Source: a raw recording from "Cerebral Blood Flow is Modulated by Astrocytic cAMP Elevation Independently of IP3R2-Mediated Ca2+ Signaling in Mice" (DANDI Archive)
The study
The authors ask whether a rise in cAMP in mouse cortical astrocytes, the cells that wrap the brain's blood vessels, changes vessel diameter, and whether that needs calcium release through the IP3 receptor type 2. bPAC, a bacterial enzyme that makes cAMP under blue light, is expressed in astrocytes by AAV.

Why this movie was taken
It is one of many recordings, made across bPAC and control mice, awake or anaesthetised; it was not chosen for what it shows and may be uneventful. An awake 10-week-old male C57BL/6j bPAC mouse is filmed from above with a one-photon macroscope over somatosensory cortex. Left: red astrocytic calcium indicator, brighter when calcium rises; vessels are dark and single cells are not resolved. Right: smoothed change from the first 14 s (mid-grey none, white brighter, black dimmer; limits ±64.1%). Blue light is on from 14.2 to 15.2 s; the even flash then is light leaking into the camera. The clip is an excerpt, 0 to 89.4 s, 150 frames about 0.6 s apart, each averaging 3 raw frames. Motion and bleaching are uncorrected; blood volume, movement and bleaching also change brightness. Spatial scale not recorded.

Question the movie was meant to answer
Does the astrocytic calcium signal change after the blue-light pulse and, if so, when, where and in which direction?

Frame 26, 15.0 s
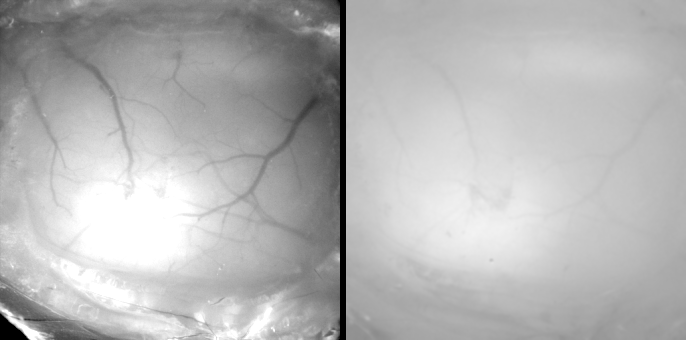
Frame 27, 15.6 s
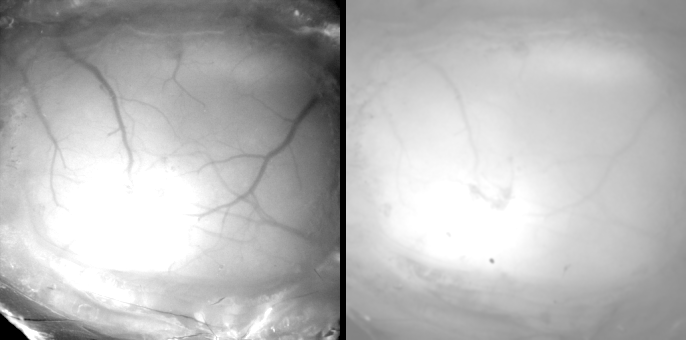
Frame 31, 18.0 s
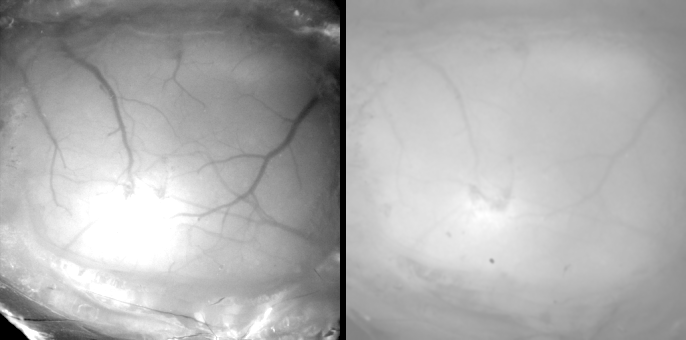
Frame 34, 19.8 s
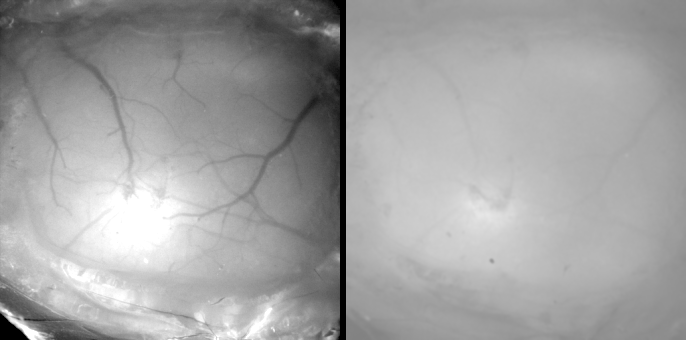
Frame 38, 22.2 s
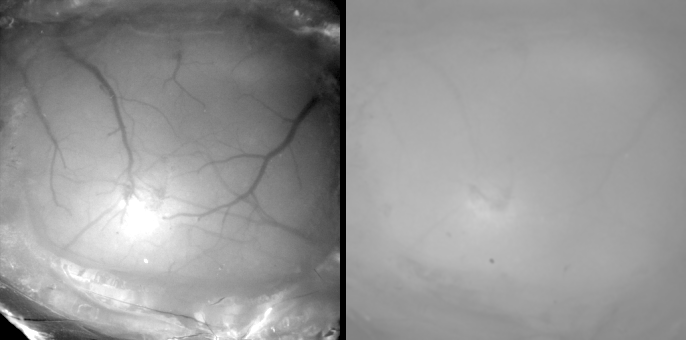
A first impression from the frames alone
A one-second cAMP-enzyme pulse is followed by a fast, field-wide, self-terminating calcium signal. Seen: after the light ends, the cortex keeps brightening from 15.6 to 16.2 s without a travelling front, then loses most of the rise by about 24 s. Known: bPAC can stay active for seconds after light, so cAMP need not fall this quickly. Inference: calcium may follow the rate of cAMP rise, or its release may desensitise, deplete stores or be terminated by pumps, rather than tracking the cAMP level. The route is unknown: IP3R2, plasma-membrane entry, or indirectly through neighbouring cells. Only one control recording was compared, so the need for bPAC is likely rather than proven.

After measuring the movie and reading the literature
Light-driven cAMP evokes a quick, long-tailed calcium signal
In all five recordings (three mice) with the light-driven cAMP enzyme, and not clearly in the one control, the red astrocyte calcium signal was raised after the blue light ended and then fell at a speed within the range of ordinary spontaneous calcium events, leaving a weak tail, so no special shut-off mechanism is needed to explain it.

Astrocytes carrying the light-driven cAMP enzyme bPAC brighten strongly in a red calcium channel after a one-second blue pulse. What is missing comes first: no cAMP trace, reference dye, IP3R2 knockout or paired pulse could be examined, and there is one control. Cause and mechanism are inferred.

In the main movie the cortex was still rising in darkness and peaked at 16.2 s, a second after lights-off, at about +50%. All 106 unclipped tiles peaked in that frame, so no front is resolvable at 0.6 s. The apparent hot spot is saturated, and elsewhere the response follows resting brightness.

The raised signal recurs in 4 of 4 other bPAC recordings, three mice in all. Three clearly exceed their own spontaneous maximum; one, just after a spontaneous event, is marginal (16.8 against 15.6%). The control changed by 2.2%, inside its spontaneous range, although its indicator was active and its light step comparable. Continued rise in the dark beats the largest spontaneous step in 3 of 4 one-second recordings. It is absent in the anaesthetised recording with a three-second pulse, where the signal falls from lights-off. That recording nevertheless keeps +37% in its first dark frame, which makes startle unlikely.

The first reader asked why the signal ends so soon and suggested desensitisation, store depletion or sensitivity to the rate of cAMP rise. The pixels do not require it. Measured the same way, evoked signals half-fall in 2.3-3.2 s in 5 of 5 recordings, inside the 0.8-6.0 s range of 30 spontaneous events (median 1.6 s). Nor does the signal fully end: 30% remains at 24 s in the main movie. The tail is cleanest under anaesthesia; one awake recording reaches baseline in 19 s. The premise that cAMP stays high is also unmeasured here: in neurons bPAC's cAMP-gated current peaks at 1.2 s and halves in 10 s, still slower than calcium, so rate sensing stays open.

The most serious rival is optical. Some red calcium indicators brighten under blue light and then decay, and this dataset does not name its indicator. The control argues against this only if it carried the same indicator.

The paper was not openly readable. Its record shows that astrocyte calcium and cAMP were imaged by design, so the basic response is probably reported there; I could not see it. Averaging and excerpting cannot create the rise, but they limit front detection and cut off the tail. I rate this a likely real, expected response with an unneeded mechanism attached.

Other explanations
1) Blue-light photoswitching of the red indicator (10-15% as the main part). For: jRGECO1a and RCaMP3 brighten under 470 nm light without calcium, RCaMP3 up to 43%, then decay (PMC13167472); indicator here is unnamed; map follows resting brightness; in the 3 s recording the fall starts at lights-off. Against: control +2.2% only, with active indicator and a comparable light-on step at the rim (890 raw units; 665-1293 in bPAC movies); 3 of 4 one-second bPAC recordings rise in the dark beyond spontaneous steps. Not closed: same indicator and expression in the control is not recorded.
2) Startle or noradrenaline (under 10%). For: awake mice with similar spontaneous events; one bPAC recording is marginal. Against: present in the 1 anaesthetised recording; not seen in the control.
3) Blood volume (under 5% for the rise; may shape the tail). Dilation would darken, and all tiles change together (inference).
4) Desensitisation, store depletion or rate sensing shaping the fall (about 20%). For: fast phase then tail. Against: fall lies within the spontaneous range in 5 of 5.
5) Leak, focus or movement: frames 28 on are dark in 1 s recordings; shift at most 0.3 px in any movie.

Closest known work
Nearest opened: PMC8522238 (passages): brief light on bPAC in neurons gives a cAMP-gated current peaking at 1.2 s and halving in 10 s. Same: enzyme, second-scale response. Differs: neurons, cAMP reporter, 50 ms flash. Left as new relative to what I could read: the shape of the astrocyte calcium response in vivo (fast fall plus tail).
PMC12554215 (passages): red-light PAC (DdPAC) in cortical astrocytes raises blood flow; its LTP persists in IP3R2 knockouts and with CalEx. No evoked astrocyte calcium trace in passages read.
PMC6981284 (passages): astrocytic calcium and cAMP in awake mice; Gs-DREADD raises cAMP for hours. No brief cAMP pulse.
PMC10487464 (passages): opto-Gq in astrocytes, macroscope and blue LED; vessels imaged.
PMC13355343 (passages): olfactory bulb astrocytes; calcium drives cAMP, the reverse direction.
PMC13167472 (passages): photoswitching of red calcium indicators, the artefact precedent.
PMC13360413 (passages): red cAMP sensor usable with bPAC and with Fura-2; shows the missing cAMP measurement is feasible.

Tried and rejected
Leak as the peak: rejected for the 1 s recordings (dark frame). Front: none at 0.6 s; in rec_16130129, rec_16130055 and rec_16130000, 22 of 128, 4 of 110 and 25 of 105 tiles peak one frame later, not mapped further. The anaesthetised tile test is uninformative (it started at the first dark frame). Hot spot: cannot be judged, clipped. Fast shut-off: not supported by the matched test. Slow tail is weak evidence in awake movies: rec_16130129 reaches baseline 19 s after its peak and ends below it; spontaneous events and bleaching contaminate it. Biexponential fits are descriptive; the anaesthetised fit used only 1,863 pixels and the control fit failed.
Processing: three-frame averaging mixes leak and dark in frame 26 but not 27-28; it hides fronts faster than 0.6 s, as smoothing hides fine detail. The excerpt stops at 89.4 s of a longer recording, so the end of the tail is partly unseen. Camera offset is not removed, so percentages are probably understated and differ in scale between movies.

